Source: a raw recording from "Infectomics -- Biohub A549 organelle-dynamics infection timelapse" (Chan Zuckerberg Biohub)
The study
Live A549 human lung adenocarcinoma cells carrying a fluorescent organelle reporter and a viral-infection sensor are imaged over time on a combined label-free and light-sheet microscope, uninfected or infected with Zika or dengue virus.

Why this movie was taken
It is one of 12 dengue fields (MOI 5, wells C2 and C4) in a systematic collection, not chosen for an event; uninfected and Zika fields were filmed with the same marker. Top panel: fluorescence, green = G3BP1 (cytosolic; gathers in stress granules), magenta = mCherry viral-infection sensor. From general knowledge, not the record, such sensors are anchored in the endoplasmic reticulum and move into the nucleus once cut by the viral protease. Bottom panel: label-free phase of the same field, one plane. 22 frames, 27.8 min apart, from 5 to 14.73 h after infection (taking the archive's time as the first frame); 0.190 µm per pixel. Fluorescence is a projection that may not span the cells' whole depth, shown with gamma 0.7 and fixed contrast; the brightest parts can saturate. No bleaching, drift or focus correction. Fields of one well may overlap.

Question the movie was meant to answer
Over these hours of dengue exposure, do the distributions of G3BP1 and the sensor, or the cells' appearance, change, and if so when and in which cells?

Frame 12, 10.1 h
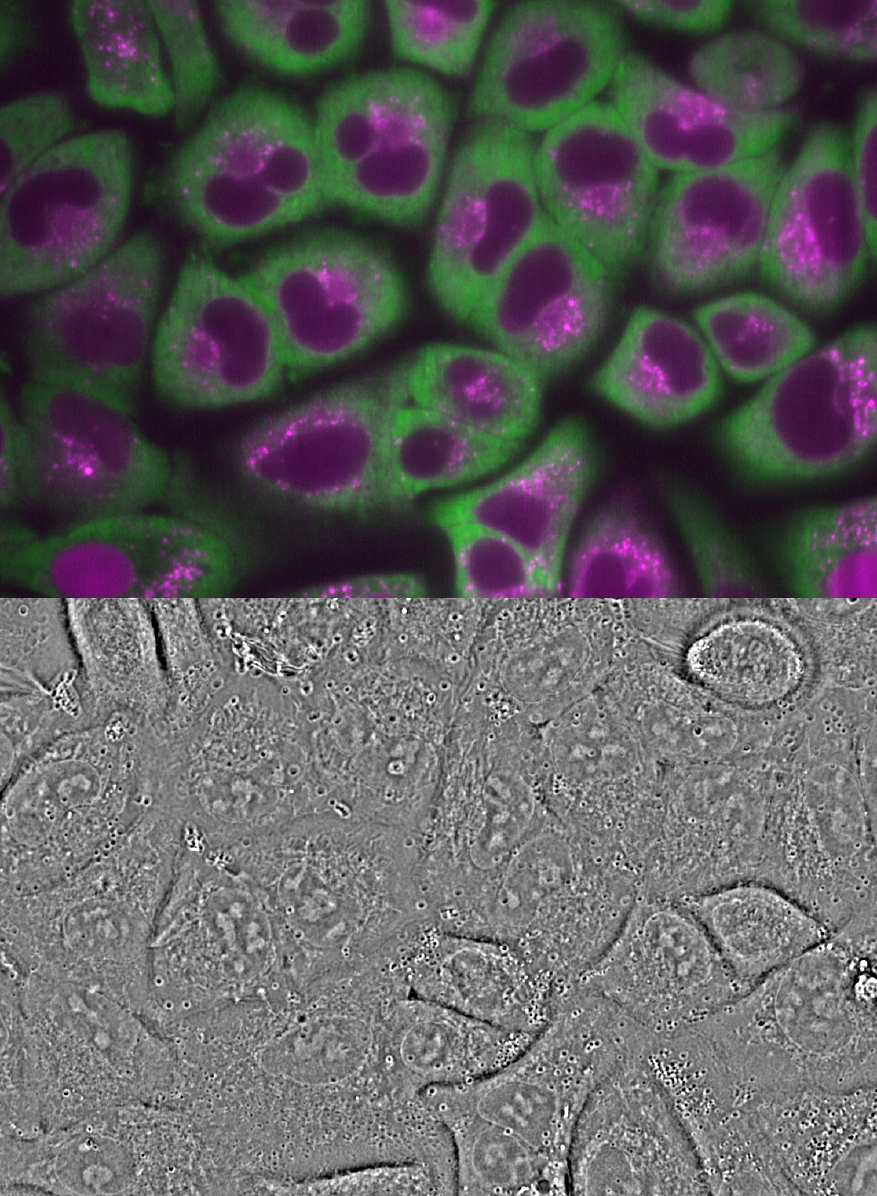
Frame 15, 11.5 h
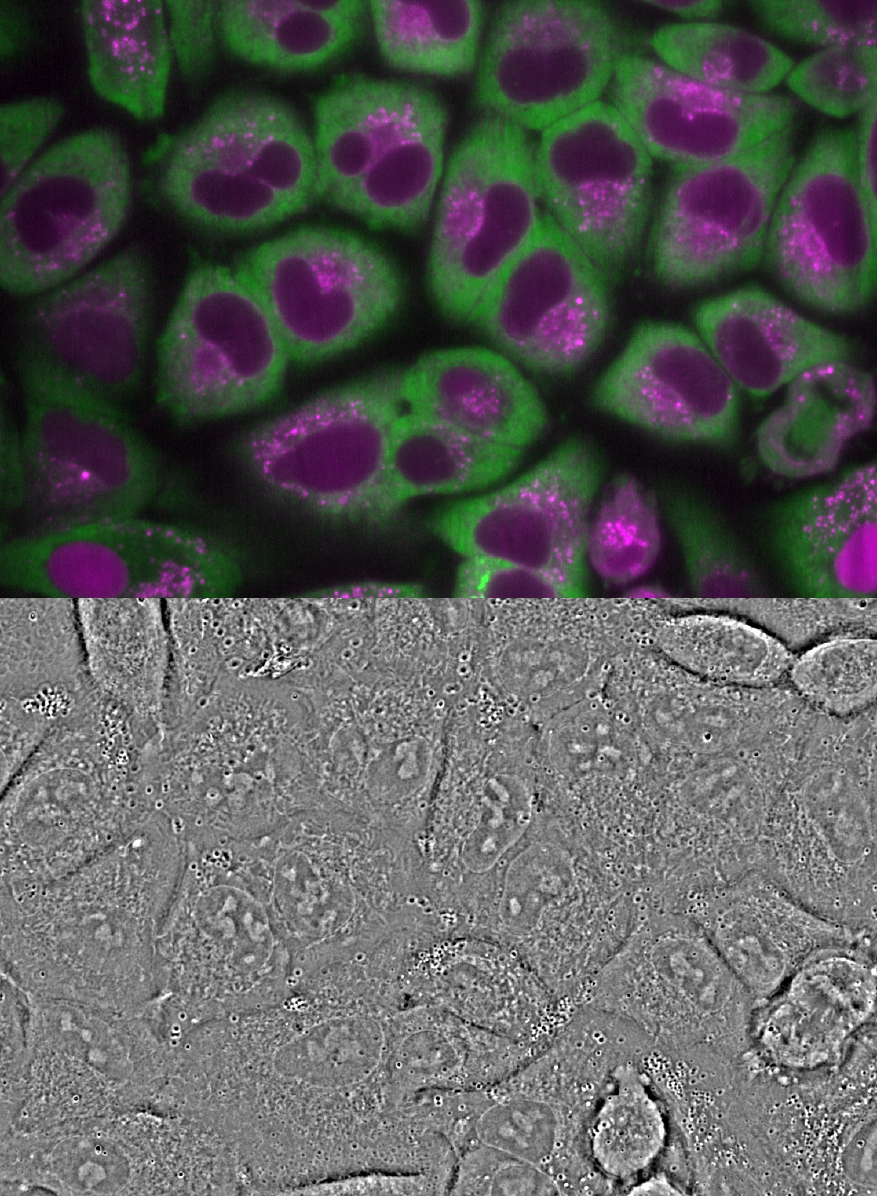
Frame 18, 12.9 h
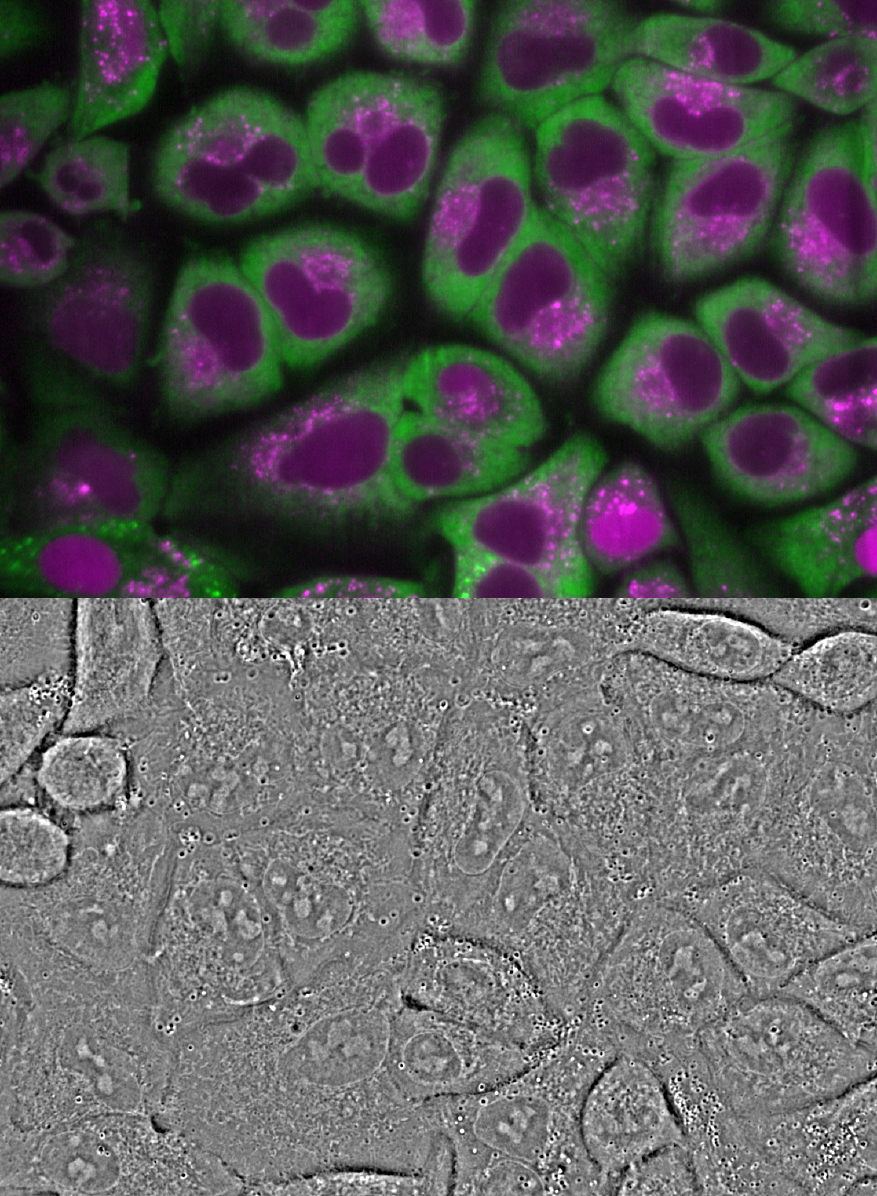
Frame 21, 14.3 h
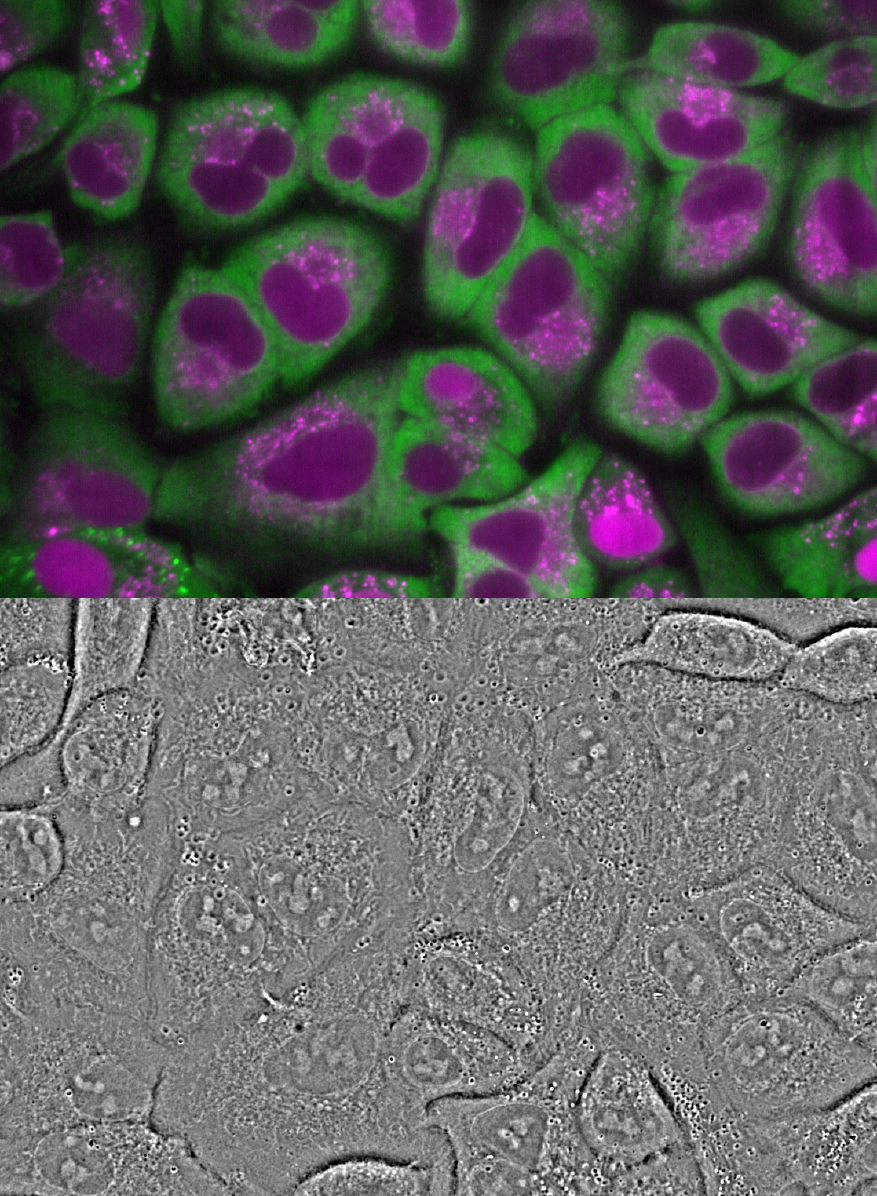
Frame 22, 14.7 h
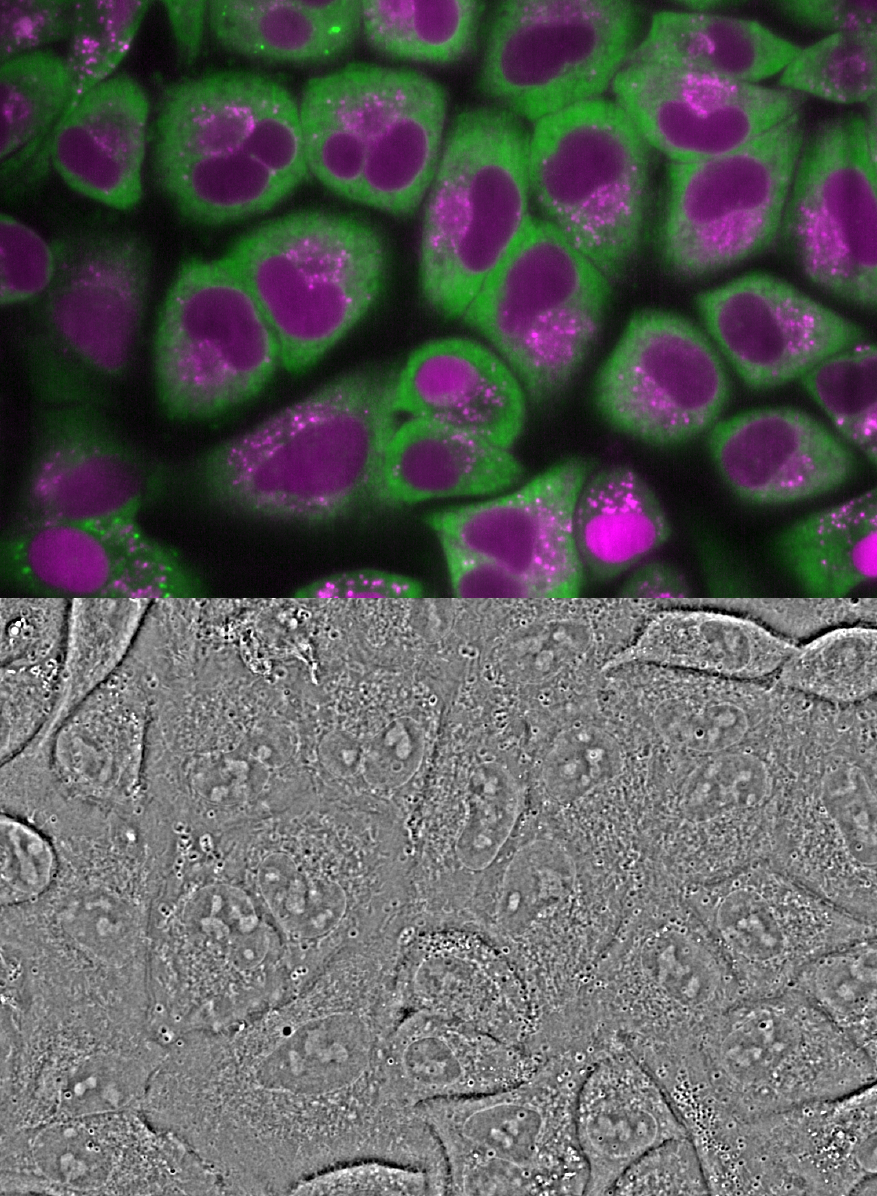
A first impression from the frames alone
Sister cells of one mother diverge in nuclear sensor late in interphase. Seen: both daughters start with similar dim nuclei. From about 11.9 h the upper nucleus gains diffuse mCherry in steps and is clearly the brighter at 13.3-14.7 h, while the adjoining lower nucleus rises much less. Established: the sisters shared one cytoplasm until mitosis, and sensors of this type report cleavage by nuclear entry. Inference: unequal inheritance of virus or ER replication sites, infection of one sister after division, or chance differences in replication could separate them. This is the cleanest internal control in the movie because focus, illumination and age are matched.

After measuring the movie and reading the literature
One of two sister cells signals infection strongly
In one pair of sister cells born during dengue exposure, the infection sensor became 2.5 times brighter in one nucleus than in the other, while six other sister pairs in a second dengue field stayed closely matched; why this one pair differs is untested.

The main limits first: this is one sister pair of 11 measured reliably in dengue fields, no viral component was imaged, and raw depth data are not available.

A cell in mitosis at the start of the movie gave two daughters by 5.5 h, and both can be followed to the end. After undoing the display gamma and subtracting background, the upper nucleus climbs from 31 at 9.6 h to 116 at 14.7 h. The lower stays at 23-24 until about 12 h, then reaches 46. The ratio goes from about 1.3-1.8 early to 2.5, and the late slope is three times steeper in the upper cell. The onset lag is about 1-2 h, depending on the baseline chosen.

The first reading needs changes. The rise is smooth, and the sisters were not equal at the outset: the upper nucleus already read brighter, and puncta overlie part of it. It is also smaller, and more green light reaches it. The projection can therefore produce part of the gap: multiplied by visible area, the ratio is about 1.4 at 12.9 h and 1.8 at 14.7 h. A fixed geometric factor would not give a growing ratio, but a changing nuclear thickness cannot be excluded. Saturation is excluded, and a boundary remains between the cells.

Do sisters usually diverge? In a second dengue field of the same well, 0 of 6 switched-on pairs exceeded 1.31. The only one as old as the focal pair stayed at 1.02-1.30. Eight uninfected pairs ended at 1.00-1.44, but two had read 1.57 and 1.95 earlier, with some discs near an edge, before converging.

The upper sister's final value lies above every uninfected nucleus measured (26-62); the lower's lies within that range. One uninfected edge cell even read 26 and later 62. So strong sensor activation is well supported only for the upper cell. The lower may be infected but later, or not productively infected. Haze outside the nuclei fell in both, but I did not measure that in uninfected cells.

My reading is ordinary variation in the course of infection between two cells that happen to be sisters. Unequal inheritance at mitosis, or infection of one sister after division, fits too; the movie cannot separate them.

The record has no paper. Dengue and Zika reporters of this design show per-cell onset near 8-9.5 h and no rise in mock; variable single-cell virus kinetics are known. My searches found no sister comparison in flavivirus infection. What remains new is one followed pair. Many age-matched pairs with a viral stain would be needed.

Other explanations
1. Unequal inheritance of virus or replication sites at mitosis (about 15%). For: birth after exposure and before the sensor rise. Against: 0 of 6 switched-on pairs in C_4_002000 diverged beyond 1.31, including the only age-matched one (pair A, born 5.9 h). Nothing viral imaged.
2. Only the upper sister productively infected, or infected after division (about 20%). For: the lower nucleus ends at 46, within the uninfected range, and one well-placed uninfected nucleus (N1 left) drifted 26 to 36 in frames 14-22. Against: the lower doubles from a flat baseline in 3 h. Not excluded.
3. Geometry, overlying signal or unequal sensor amount (about 15% as main cause; a likely contributor). For: higher starting ratio, more green over the upper nucleus, smaller area. Against as sole cause: a fixed factor does not give a ratio growing from about 1.4 to 2.5 or different onset times; upper area stayed at 87-92 um2 in frames 18-22 while its mean rose from 63 to 101. A progressive change in nuclear thickness cannot be excluded without z data.
4. Saturation, bleaching, drift or gamma: unlikely, since adjoining nuclei are compared in the same frame after linearisation.
5. Fusion: a boundary stays visible to frame 22.

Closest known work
Nearest: PMC9640912 (passages read): ER-anchored NLS reporter in dengue-infected U2OS cells; nuclear signal from about 8 h, linear rise, none in mock, half-maximum time determined for 23 single cells. Same: sensor logic, timing, per-cell onset. Differs: no sister comparison in the passages found. Left as new: one followed sister pair that diverges.
PMC5850402 (passages read): NLS-GFP Zika reporter incl. A549; first nuclear signal 8-9.5 h in individual cells, none in mock; suggests use for studying mitosis. Differs: Zika, no sister analysis in the passages found.
PMC4697809 (passages read): single live A549 cells with reporter dengue virus; heterogeneous, stochastic interferon response. No sister pairs found.
PMC8100109 (passages read): poliovirus single-cell kinetics with high cell-to-cell variation. Other virus, no sisters found.
PMC4697819 (abstract only): phage P22 carrier episome inherited by one daughter; in bacteria.

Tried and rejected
Automatic nuclear contours from green leaked at cell edges and took in the puncta zone of the upper cell, so discs were used. The top-right pair first landed off the nuclei (2.25) and was re-measured at 1.05. The right-edge pair born at frame 15 (2.23 in a check, 2.08) was set aside because one cell is cut by the frame and partly under puncta. Pair M3 read 1.40, 1.20, 1.56 at frames 12, 18, 22 with the brighter sister swapping, a measure of the noise. Uninfected pair N2 had one disc in background (11.8) and was discarded. Uninfected N3 right cell read 26 at frame 12 and 62 at frame 22: an apparent 2.4x rise without infection, in a cell at the frame edge; it counts against treating a doubling as proof of infection. Non-sister cells in C_4_002000: median ratio 1.46, 7% at or above 2.5, against 1.14 for sisters; descriptive, not independent, most sisters young.

